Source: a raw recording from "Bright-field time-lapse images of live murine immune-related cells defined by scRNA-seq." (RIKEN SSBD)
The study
The depositors filmed single live mouse cells, then isolated them with an automated cell picker and profiled them by single-cell RNA sequencing, which gave each cell its type. One set covers three cell lines (T cell, leukemia, hematopoietic progenitor); the other covers primary blood CD4+ T, CD8+ T and B cells.

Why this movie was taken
It is one of many recordings made to pair label-free images with sequencing-defined cell types, and was not chosen for any event. The cell was assigned to the leukemia line; the three lines were imaged as a mixture (inferred from the file name). Greyscale bright field, Nikon Ti2-E, 20x, one focal plane; brightness is optical contrast and depends on focus, with no reporter. 30 frames, 1 min apart, 0 to 29 min. The 32 x 32 µm crop was enlarged 4x (0.08 µm per pixel as shown), so fine detail is limited. It appears re-centred on the cell in each frame (inferred), so travel cannot be read from position and surrounding objects may shift. Any other cell in view is of unknown type. No treatment, stimulus or control is recorded; medium, temperature and substrate are unknown.

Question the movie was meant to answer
No specific question is recorded; what do the cell's outline, texture and contacts look like over 29 min, and do they change?

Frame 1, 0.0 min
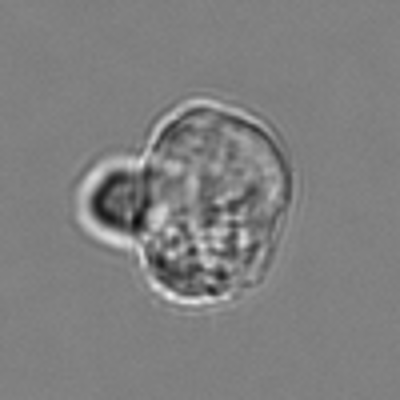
The main subject is a living mouse cell, later assigned to the leukemia line by its RNA. Blood-lineage cells of this kind normally hold their shape through a thin actin-myosin cortex under the membrane: contraction rounds the cell, while local actin assembly pushes out ruffles or lamellae. Inside, the nucleus displaces mitochondria, vesicles and lysosomes to one side. With no stimulus recorded, the movie probes how this unperturbed cell keeps or remodels its outline, interior and contacts over half an hour, before its transcriptome is read.

At the start the cell is polarized and appears intact, about 11 by 16 µm with a continuous border. One half is packed with coarse granules, probably vesicles and other organelles, while the smoother opposite half may hold the nucleus, though no nuclear envelope is resolved. On the granular side, the margin extends a thin, low-contrast flap that could be a lamella or ruffle seen edge-on.

A dome-shaped body 5–7 µm across presses against the flank, with a dark line at the junction. A large bleb or lobe of the same cell is the more likely reading: in another recording of this leukemia line, a lone cell carries a similar strong-rimmed dome, also dark at its base. A small neighbour or an apoptotic fragment remains possible, and one frame cannot show whether the two are continuous.

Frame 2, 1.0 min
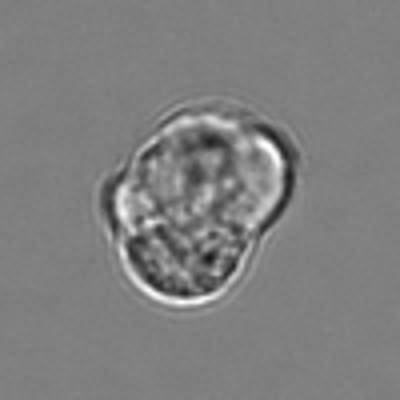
The cell is reshaping its surface while moving quickly, most likely by blebbing: cortical actomyosin pressurises the cytoplasm, and the membrane swells outward wherever the cortex detaches or weakens. Judged against the fixed background, the cell has shifted about 8 µm across the dish in this minute, roughly toward the dome. The dome is now a shallow bulge, about 5 µm wide, on that flank, and its edge lies beyond the dome's former tip. The body has therefore moved up into the dome at least as much as the dome was pulled back. In other cells, a new cortex retracts a bleb within 1–2 min [PMC4632591], which fits this pace.

The opposite flank has pushed out a broader bulge, roughly 9 µm across. It is smooth and poor in granules, as expected when fluid enters a bleb before organelles do. Both bulges have reversed edge contrast, so they probably sit at a different focal height from the first dome. The cell may be crawling, drifting or rolling; rolling would also change which bulges face the camera.

The thin flap is no longer evident, but the granule-rich pole persists, so the cell keeps its internal polarity.

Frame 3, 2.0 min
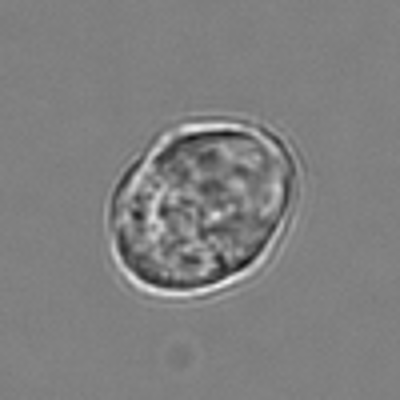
The cell has smoothed its surface into a single continuous oval of about 12 by 16 µm, probably by rebuilding actin cortex under the bulges and evening out tension around its edge. The bulges appear to have been absorbed into the body as much as pulled back: the cell still reaches about as far on both flanks, while the notches beside them have filled and the old long axis has shortened. The new long axis runs roughly between the two former bulge sites. Short stretches of reversed edge contrast remain there, suggesting those margins still lie at another height.

Granules now spread beyond the old granule-rich pole, into the flank where the shallow bulge was, while the opposite flank stays smoother. Cytoplasmic flow during the shape change could carry them, so the polarity I called stable is weaker than it looked. A roll of the cell could also produce both the new axis and the rearranged granules. No separate body is resolved, further favouring blebbing over an attached neighbour.

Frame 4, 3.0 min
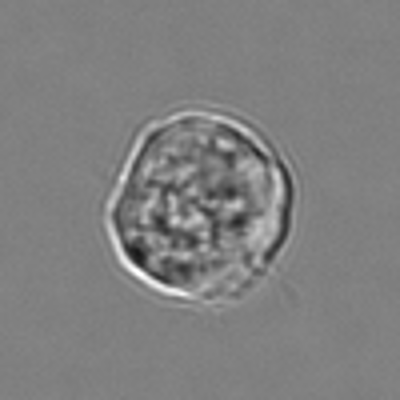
The cell has not settled: it rounds up from an oval to roughly 14.5 by 15 µm while opening a new active margin on one side, so the smooth outline at 2 min was a pause in remodelling at most. Along about 8 µm of that side, reversed edge contrast borders a pale, granule-poor crescent. This could be a broad, shallow bleb or a lamella that excludes organelles, lying at a different height from the rest of the rim.

Next to it, the border that was crisp a minute ago becomes faint and ragged, as expected if actin is pushing out a thin ruffle. A faint streak, 2–3 µm long, projects beyond it and may be a filopodium or retraction fibre. Blebbing alone explains this ragged edge poorly, so the cell may mix pressure-driven and actin-driven protrusion.

Granules are now spread through most of the interior, with a dark cluster against the margin opposite the crescent. Cytoplasmic flow could do this, but rolling remains possible.

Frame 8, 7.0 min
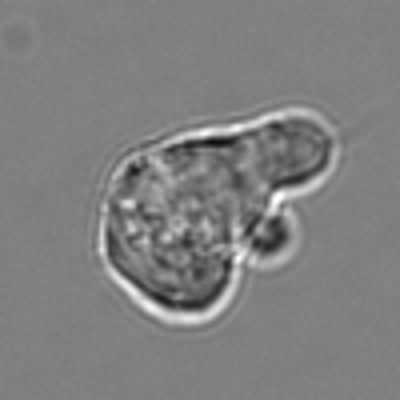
The cell stays rounded for two minutes, then breaks symmetry, first spreading a thin margin and then drawing its body away from a thick lobe. At 6 min the side partly facing its travel has faint fan-like wisps and a tapering process about 5 µm long, suggesting actin-driven ruffling, with a retraction fibre or folded lamella edge. By 7 min these are mostly gone, and a blunt lobe about 6 µm wide remains on that side, bringing the cell to about 20 µm long.

On the dish, the lobe lies within the ground the cell already covered at 6 min, while the rest of the body has extended about 6 µm in another direction. The lobe is therefore at least partly old margin left standing, perhaps held at its tip, and not simply a new outgrowth. Its textured cytoplasm fits this; a faint streak beyond the tip may be a fibre.

A rounded body about 4 µm across sits in the cleft beside the lobe, near where the tapering process stood. The process may have drawn up into a knob, though a new bleb or a fragment is possible. A blurred background spot shifts exactly with the fixed background, so the cell is travelling, about 2–6 µm per minute here. Crawling and passive drift cannot yet be told apart.

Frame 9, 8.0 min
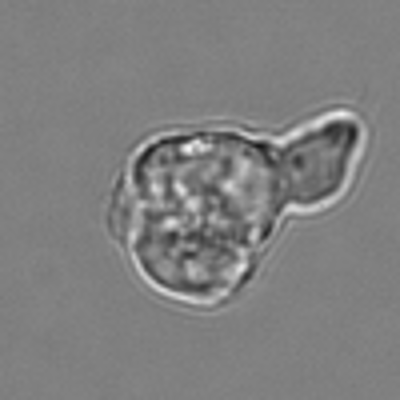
The cell is separating into a rounded, granule-rich body, about 12 by 13.5 µm, and a distinct lobe joined by a base about 5 µm wide. A notch now marks both sides of that base, where only one side was indented before, so cortical tension has probably rounded the body while the lobe persists. Body and lobe tip both advance about 6 µm across the dish in this minute, so the lobe now reaches new ground and any hold at its earlier position has been lost.

The lobe has become angular and smoother inside, with one dark granule near its base. Actin may be stiffening and extending its tip while organelles stay in, or return to, the body. Inflow of fluid under contraction could also move it, and a change in lobe thickness could hide texture.

The small body beside the lobe has gone, leaving a straight margin with a thin fringe, which fits a bleb or process being reabsorbed, though a fragment leaving is possible. Opposite the lobe, on the side the cell is moving away from, there is a new faint flap about 2 µm wide. It may be trailing membrane, a shallow bleb or a lamella. One minute of shared movement does not establish a lasting front and rear.

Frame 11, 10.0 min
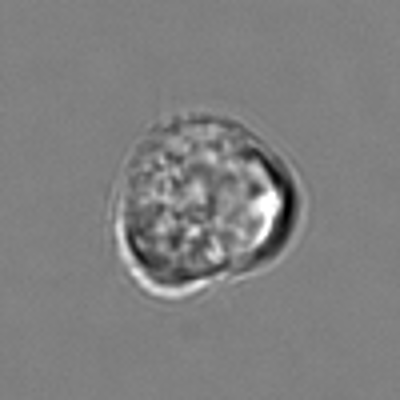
The cell withdraws its lobe and returns to a compact, rounded form while speeding up, so the protrusion was short-lived and did not become a lasting leading edge. Most of the withdrawal takes a minute: by 9 min only a smooth round knob about 3 µm across remains, while the body enlarges to about 13 by 16 µm, as expected if contraction returned lobe cytoplasm to it. By 10 min the knob has gone, with no fragment left at its former place, and the cell is about 14.5 µm across. It moves about 8 µm, then 14 µm across the dish in these two minutes. Such rapid collapse and rapid movement favour cortical contraction with weak or no anchorage, and make drifting or rolling as likely as crawling.

The cell has meanwhile formed a new smooth crescent, about 2 µm wide, on a side facing its travel, ending at a notch. It is probably a broad bleb or lamella; its strong, reversed edge contrast suggests a different height. Across from it, the trailing margin is faint and ragged, with a few thin streaks that may be retraction fibres or ruffles. This recalls 3 min, suggesting repeated remodelling, although rolling could contribute.

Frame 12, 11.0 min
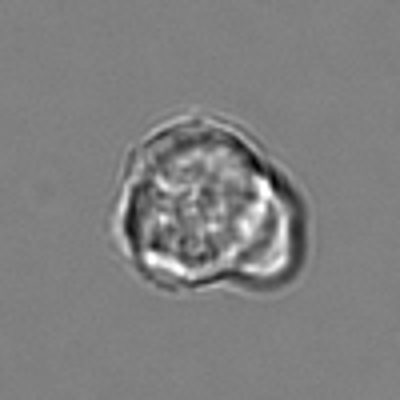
The cell inflates the crescent seen at 10 min into a rounded lobe, about 8 µm along its base and 4 µm deep, on the side facing its travel. It moves about 16 µm across the dish in this minute, more than its own diameter. The swelling is concentrated toward the notch, while the other end of the crescent flattens. Its smooth rim and granule-poor interior favour a pressure-driven bleb over a thin lamella, although actin growth could contribute. A bleb pushed out ahead could help the cell advance, but a weakly attached cell carried by the medium could move this fast without it.

A strong-contrast band separates the lobe from the granule-rich body, now about 11 by 13 µm. It could be old cortex left at the bleb's base and holding organelles back, or simply the optical edge of the thicker body.

Elsewhere, the ragged margin becomes crisp, with a small notch and a thin flap beside it, and a shallow shelf about 2 µm wide appears on the far side of the main notch. Their reversed contrast could partly reflect height changes. The cell is probably deforming its surface at several sites at once, with its largest bulge toward the direction of travel.

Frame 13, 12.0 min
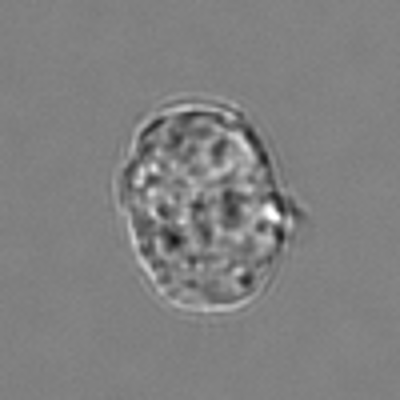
The cell absorbs its lobe within a minute and becomes a smooth oval of about 13 by 16.5 µm, much as it did at 2 min, while moving another 16 µm or so across the dish in about the same direction. The body has thus moved up past its lobe as well as pulling it in, so losing the bulge does not mean losing the direction. The speed of absorption fits a pressure-driven bleb whose margin regains cortex while its contents rejoin the body. The main notch has filled, suggesting the body expanded around the lobe. Rolling in a current could also carry the lobe out of view.

The band at the lobe's base is gone and granules now spread almost to the margin, as expected if a barrier of old cortex broke down and cytoplasm mixed. If the band was only an optical edge, flattening of the cell would remove it too; the thinner rim and clearer granules fit flattening or a focus change.

On the former lobe side, the cell keeps a pointed tag about 1.5 µm long, probably folded membrane or a retraction fibre, though a new filopodium is possible. A small, shallow bulge remains on the opposite flank.

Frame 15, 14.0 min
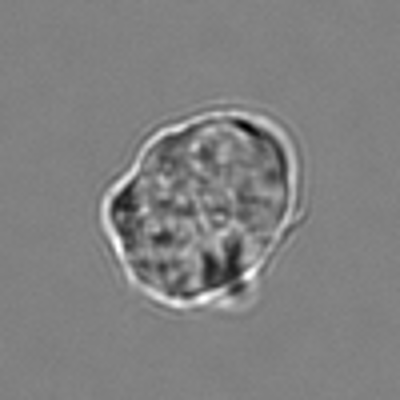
The cell slows, extends a large lobe, then moves up to it and absorbs most of it within the next minute. By 13 min the lobe is about 7 µm long on a 6 µm base, beside the site of the pointed tag, while the body has moved only about 3 µm. Its smooth interior, with few granules near the base, fits fast inflow of fluid. Its pointed tip and nearly straight edge are less typical of a simple bleb, so actin or brief attachment at the tip may stretch it. Opposite, the body carries faint spikes about 2 µm long, possibly filopodia or retraction fibres.

By 14 min the body has moved about 9 µm toward that general side, leaving only a 2–3 µm knob that lies within about 4 µm of the lobe tip's former place on the dish. The lobe therefore shortened partly because the body advanced into it, as expected if its tip held the surface for a moment, with cortical contraction behind. Passive drift of the body past a held tip would look similar. Two dark wedges beside the remnant may be folded surface or crowded organelles. The far flank now has a blunt corner packed with dark material, perhaps pushed there by the moving cytoplasm, although rolling could also move it.

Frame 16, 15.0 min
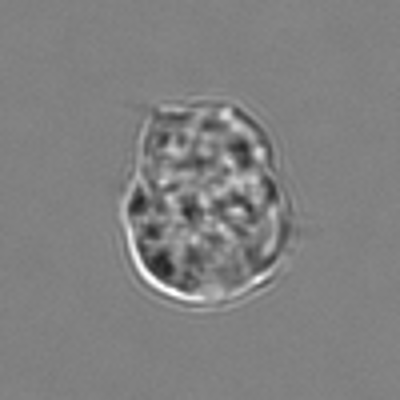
The cell completes withdrawal of its lobe and pinches its body into two parts as it moves about 7 µm, leaving the narrower part at its trailing end. The 2–3 µm knob is gone and its margin is now a smooth, rounded arc, as expected if cortical tension pulled the remnant in. The trailing end has become a blunt part about 10 µm wide, joined at a shallow waist to a 13 µm wide body. It barely extends the cell, now about 16 µm long, so the flanks have mostly drawn in, probably through local cortical contraction. Its granules continue across the waist, unlike a fresh, organelle-poor bleb, and nothing here establishes cell division.

This end has a flat edge and a faint streak about 2 µm long at one corner. At a trailing end, a retraction fibre or briefly held membrane is the simpler reading, though actin ruffling is possible. A thin crescent beside the body may be a new shallow bleb or fold. The dark wedges have dispersed and granules look coarser throughout, through cytoplasmic mixing, rolling or a height change.

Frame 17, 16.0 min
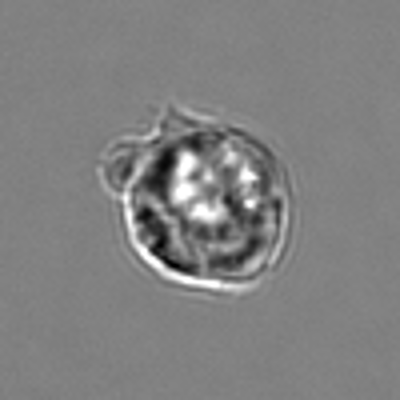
The cell pulls its blunt end back into the body and rounds up, so the waist at 15 min was a passing contraction, and its loss argues against cytokinesis. The main body is now about 13 µm across and covers less area than before, so it has probably become taller as cortical tension drew the margin in.

Where the blunt end withdrew, the cell leaves a thin, granule-poor pointed flap about 2 µm high, near the corner that carried the streak. It may be a ruffle or membrane held briefly at its tip. Near the former waist, the cell has a new rounded bulge 3–4 µm across. It is probably a bleb, driven out by the same contraction through a weak patch of cortex, although it contains a small dark feature and could be folded membrane.

Inside, strong light patches now occupy the centre, with dark material around them toward the edge. Organelles may be packed around a central nucleus, but a thicker cell or changed focus could produce the same contrast.

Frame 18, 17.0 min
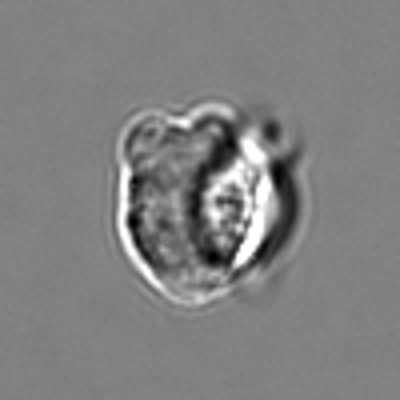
The cell becomes strongly lopsided in thickness, probably because contraction has heaped its contents to one side while the other half spreads or thins. About half the body is now finely textured with a crisp rim. The other half holds a high-contrast mass roughly 5 by 10 µm, edged by a dark crescent 2–3 µm wide. That flank may be a large bleb or a rolled-up part of the cell above or below focus; an overlapping neighbour is less likely but not excluded. The central patches at 16 min are gone, which weakens the idea of a central nucleus ringed by organelles.

The pinched bleb has broadened into a shoulder about 3–4 µm wide, still holding a small oval feature, perhaps a vesicle or fold, so it is probably merging with the body. Beside it, the pointed flap has given way to a smooth, rounded bulge, suggesting its tip lost any hold. A blurred dark spot by the thick flank could be a small bleb, or debris.

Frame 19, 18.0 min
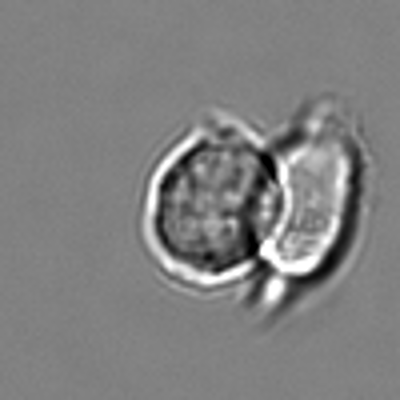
The cell now appears as two parts: a granule-rich part that rounds up to about 11 by 12 µm, and the thick flank, resolved as a body of about 7 by 11 µm pressed against it. The second body has its own nearly continuous rim, a different texture and a concave side fitted to the round part. Faint extensions at both ends may be lamellae or retraction fibres.

Two readings remain. One cell may have pinched unequally, with its second part raised to another height; in another recording of this line, a lone cell briefly shows a bright, dark-rimmed part beside a smooth one. Or a neighbour may have come in from above or below. No second cell lay beside this one at 16 min, and the cell has moved only about 2 µm per minute since, so a sideways arrival is unlikely and I lean toward one cell.

A lens about 2 µm wide at the junction holds a few light spots and could be overlap or a shallow bleb. Close fit alone cannot show adhesion. The slow travel suggests the cell has found some hold on the surface.

The two bulges on the round part have been absorbed, leaving one low peak, as expected if cortical tension evened out its surface.

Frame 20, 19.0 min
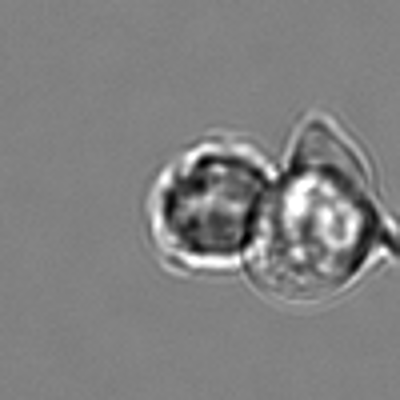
The second body turns from a smooth, concave profile into a granular, rounded form about 11 µm across, with a thin sheet and a tail, so it is living cytoplasm in active motion and not a fragment. Its sheet is a peaked, granule-poor triangle about 4 µm high, probably a lamella built by actin. The tail, on the side away from the contact, leaves the view and may be a retraction fibre or another thin protrusion.

The rounded part now covers only about 8.5 by 10 µm, down from 11 by 12, with dark clumps near its edge, while staying within about 1–2 µm of the same place on the dish. It may have contracted into a taller shape or be partly overlapped by its neighbour. One part gains about as much area as the other loses, as expected if cytoplasm flows from the contracting part of one deeply pinched cell into the active part. A continuous dark boundary separates them, however, which would also fit two touching cells, and area is not volume.

Contact persists through these changes. Because coarse granules and a thin flap, seen at the start, now mark the larger body, it may be the same cell's active end.

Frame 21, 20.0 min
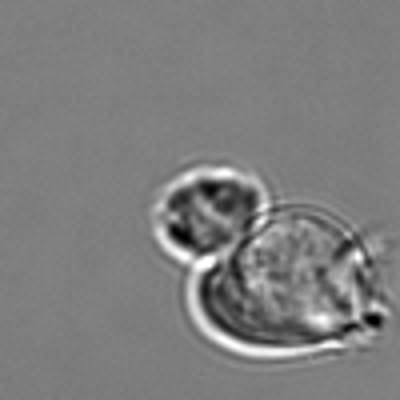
The larger body changes from a rounded form with a peaked sheet into a broad one of about 12 by 15 µm, probably by flattening and spreading while protruding at a new site. Its triangular sheet is gone within a minute, showing that this lamella was unstable. Beside the contact, it now has a strong-rimmed crescent 2–3 µm wide, bounded inside by a dark arc. This could be a broad bleb outside older cortex or a fold at another height. On its far side, the long tail is replaced by a dark knot about 1.5 µm wide and faint ragged projections, perhaps a contracted process with retraction fibres.

The smaller part draws into an oval of about 7.5 by 9 µm and keeps a rim along most of the junction. It has stayed within about 1 µm of the same place on the dish since 18 min while the larger body turns about it, so it is probably the attached part and the larger body the free, active one. The larger body gains more area than the smaller loses. Flattening alone could explain that, so it does not separate two cells from one constricted cell.

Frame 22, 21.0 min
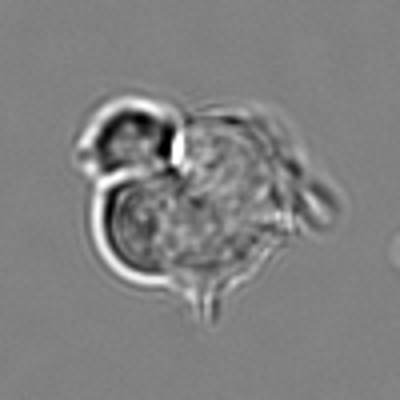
The larger body spreads further, to roughly 14 by 17 µm, and bulges on both sides of the smaller part, which now sits in a notch as a compact dome of about 6.5 by 8 µm. The dome's darker margin and stronger edge fit contraction into a taller shape. Its border is sharp along two sides but fades at the inner corner, where the larger body may overlap it or a cytoplasmic neck may join them.

The dome still has not moved by more than about 1 µm since 18 min, so it is probably anchored while the body spreads around it. The two parts' combined footprint is now roughly 40% above that of the single cell at 12 min. It grew stepwise over several minutes and no second cell was seen arriving. That fits one cell flattening with a contracted, attached knob, although an adherent partner is not excluded and area is not volume.

Away from the dome, the larger body replaces its dark knob with an elongated loop about 3.5 µm long, possibly folded membrane, and bears paired thin processes, perhaps retraction fibres left as its edge moved. Beside them, a rounded lobe with a smooth, strong rim could be a broad bleb, so protrusion remains multisided.

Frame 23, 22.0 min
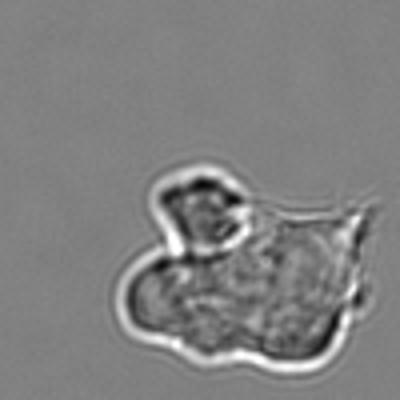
The smaller part gives up its fixed place and moves about 7 µm across the dish, with the larger body lying mainly ahead of it, so it now behaves like a trailing end being pulled. It has changed from a dome into an angular form of about 8 by 7.5 µm, narrower toward the junction, as if its contact were held while its free surface contracted. Its rim is now nearly closed, and the inner corner that faded at 21 min is bounded by a strong edge. This could mark a second cell. It does not prove one: in another recording of this line, the neck of a lone cell's persistent knob is at times crossed by such a line and at other times plainly open.

The larger body lengthens to about 20 by 13 µm, with rounded lobes at both ends. Between the junction and a sharp far corner, its margin forms a shallow concave arc about 8 µm long. In adherent cells such arcs form where contractile cortex is stretched between anchored points, so the corner may be briefly attached. The paired processes have gone and a dark knob about 1.5 µm wide replaces the loop, probably through retraction or refolding of membrane. The scalloped opposite edge suggests uneven cortical tension rather than one stable front.

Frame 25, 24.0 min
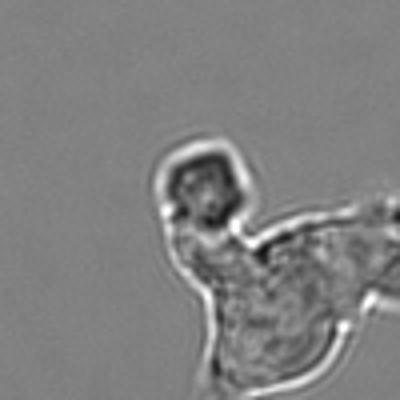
The larger body reorganizes into an elongated, branched form that reaches forward while the compact part follows behind, most likely by actin-driven spreading at its far end and contraction along the sides. The compact part moves about 8 µm, then 6 µm across the dish. At 23 min the far margin, on the side facing this travel, breaks into a ragged, granule-poor fan while the lobe flanking the compact part shrinks to a bulge about 3 µm wide. By 24 min the fan has given way to a broad arm about 7 µm wide that leaves the view. The concave arc has become convex, so any anchorage at its corner was brief.

The compact part rounds into a dome, then turns angular, still about 8 µm across, and the larger body narrows toward it into a 5–6 µm stalk, as if it dragged on the surface under tension. A spreading front with a compact trailing knob is the layout of migrating leukocytes, whose rear is the uropod [PMC2808253].

The rim between the parts opens at 23 min, with texture running through, and only partly returns by 24 min. This favours one cell with a uropod-like knob, though an adherent partner dragged along is not excluded. Drift in the medium past a dragging knob could give the same order.

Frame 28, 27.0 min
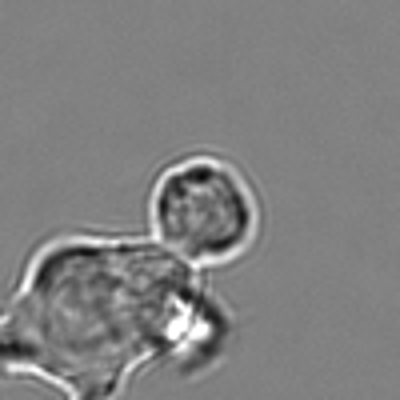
The larger body takes back its arm and comes to lie on another side of the compact part, so the front-to-rear order of the past few minutes breaks down. At 25 min the arm has curled into a rounded lobe fringed by a faint, ragged sheet, probably a collapsing lamella, and the compact part still follows at 4–5 µm per minute. By 26 min the lobe is gone, and pale mounds beside the neck suggest blebs or folded membrane. By 27 min the body reaches out on the other side, with two tapering extensions leaving the view. The compact part appears to have jumped about 16 µm and now lies beside the body's path, no longer behind it. So sudden a shift suggests that its hold was lost and the cell turned or was carried. A very high-contrast structure, about 4 by 5 µm, sits near the junction and may be a thick fold or bleb out of focus.

The compact part stretches into an oval, then rounds to about 8 µm, while its junction narrows from 5–6 to roughly 4 µm, as expected from local cortical contraction. At 26 min texture runs through the neck with no clear rim, favouring one deeply constricted cell. By 27 min a thin line again crosses the junction, so an overlapping neighbour remains possible.

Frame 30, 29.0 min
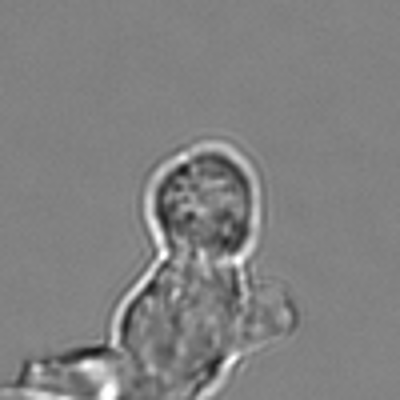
The compact part reconnects broadly with the larger body, probably because the ring of contracted cortex at the neck relaxes. At 28 min a thin line still crosses the narrow junction. By 29 min the neck is about 6 µm wide, with granular texture running through and only a short edge at one corner. This again favours one deeply constricted cell, although an overlapping partner is not excluded. The larger body has swung toward line with the knob, which is now about 9 µm across, and the two shift together, with the knob moving about 19 µm in this last minute.

The high-contrast structure becomes a smooth dome at 28 min, about 6 µm along its base and 3.5 µm deep, then a faint, ragged flap. It may be a bleb that flattened, or a raised lamella that lay back down. On its far side, the body draws in one tapering extension by 28 min, then shows a flat-edged, high-contrast fold, perhaps a lamella or another cell.

The movie ends with outline, texture and contacts still changing and no lasting front. The knob has outlasted the protrusions. It was held at 18–21 min and trailed at 21–26 min, as a uropod-like rear would, but it lay to the side of the path at 27–28 min, so its role is not fixed.

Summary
This blood-lineage cell appears to keep its shape through competition between a contractile actomyosin cortex, which rounds it, and local protrusion, which repeatedly breaks the rounding, while it travels across the dish. Without labels, these mechanisms are inferred from shape and speed. From 0 to 3 min the cell exchanges a dome-shaped bulge for others, smooths to an oval at 2 min, then opens a new pale margin. A large lobe stands out at 7–8 min, at first partly left behind as the body moves, and is gone by 10 min; further lobes form at 11 and 13 min. Smooth, granule-poor bulges that vanish within a minute or two fit blebs; ragged fans, pointed flaps and wisps fit actin-driven ruffles or lamellae. A waist at 15 min relaxes by 16 min, arguing against cytokinesis. Judged against the fixed background, the cell moves about 2–16 µm per minute until 16 min and nearly halts at 16–21 min. In that pause a compact part, 7–9 µm across through most of the rest, separates visually from a larger, mobile body. The body spreads (20–21 min), then moves off with the compact part behind it (21–26 min), extends and withdraws an arm (24–26 min), changes side (27 min), and shares a broad, textured junction with the compact part at 29 min.

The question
The movie answers this partly. Outline clearly changes: compare the domed cell at 0 min, the lobed cell at 8 min, the waisted cell at 15 min and the knobbed form at 29 min. Texture also changes, from granules grouped at one pole (0 min) to spread throughout (15 min) and sparse in the lobe (8 min), but rolling, thickness and focus contribute, so organelle movement is not measured. Contacts are not fully resolved. A closed rim at 20 and 22 min could mean two touching cells, but continuous texture at 23, 26 and 29 min, the lack of any visible arrival, and a similar long-lived knob on a lone cell in another recording of this line favour one constricted cell. Of three other leukemia recordings compared, two show knobs or domes; one T-line and one progenitor recording stay nearly round. So few cells cannot establish a leukemia-specific trait.

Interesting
1. The cell covers roughly 180 µm net in 29 min, with steps of up to about 16–19 µm (a few steps are less certain). Lobes at 10–13 min form on the side facing travel, which could mean bleb-assisted advance. However, a nearly round progenitor cell in another recording shifts about 100 µm in a similar direction, so passive drift or rolling may carry much of this movement. I am confident of the displacement, not of its cause. Uncropped fields with floating beads or fixed cells, and myosin or Arp2/3 inhibition, would separate crawling from drift.

2. The compact part outlasts every protrusion from about 18 to 29 min. It stays within about 1 µm of one place at 18–21 min, then trails the body for about 30 µm at 21–26 min, as expected of an attached, uropod-like rear [the uropod is the rear of migrating leukocytes, PMC2808253]. It lies to the side at 27–28 min, so the polarity is not lasting. I lean moderately toward one cell over a dragged partner. Membrane and nuclear dyes in 3D and photobleaching across the neck would decide.

3. Smooth and ragged protrusions appear close together or replace each other within minutes (3, 23–26 and 28–29 min), suggesting a switch between pressure- and actin-driven protrusion. Confidence is moderate for the shapes, low for the mechanism. Faster F-actin imaging on surfaces of controlled adhesiveness would test it.

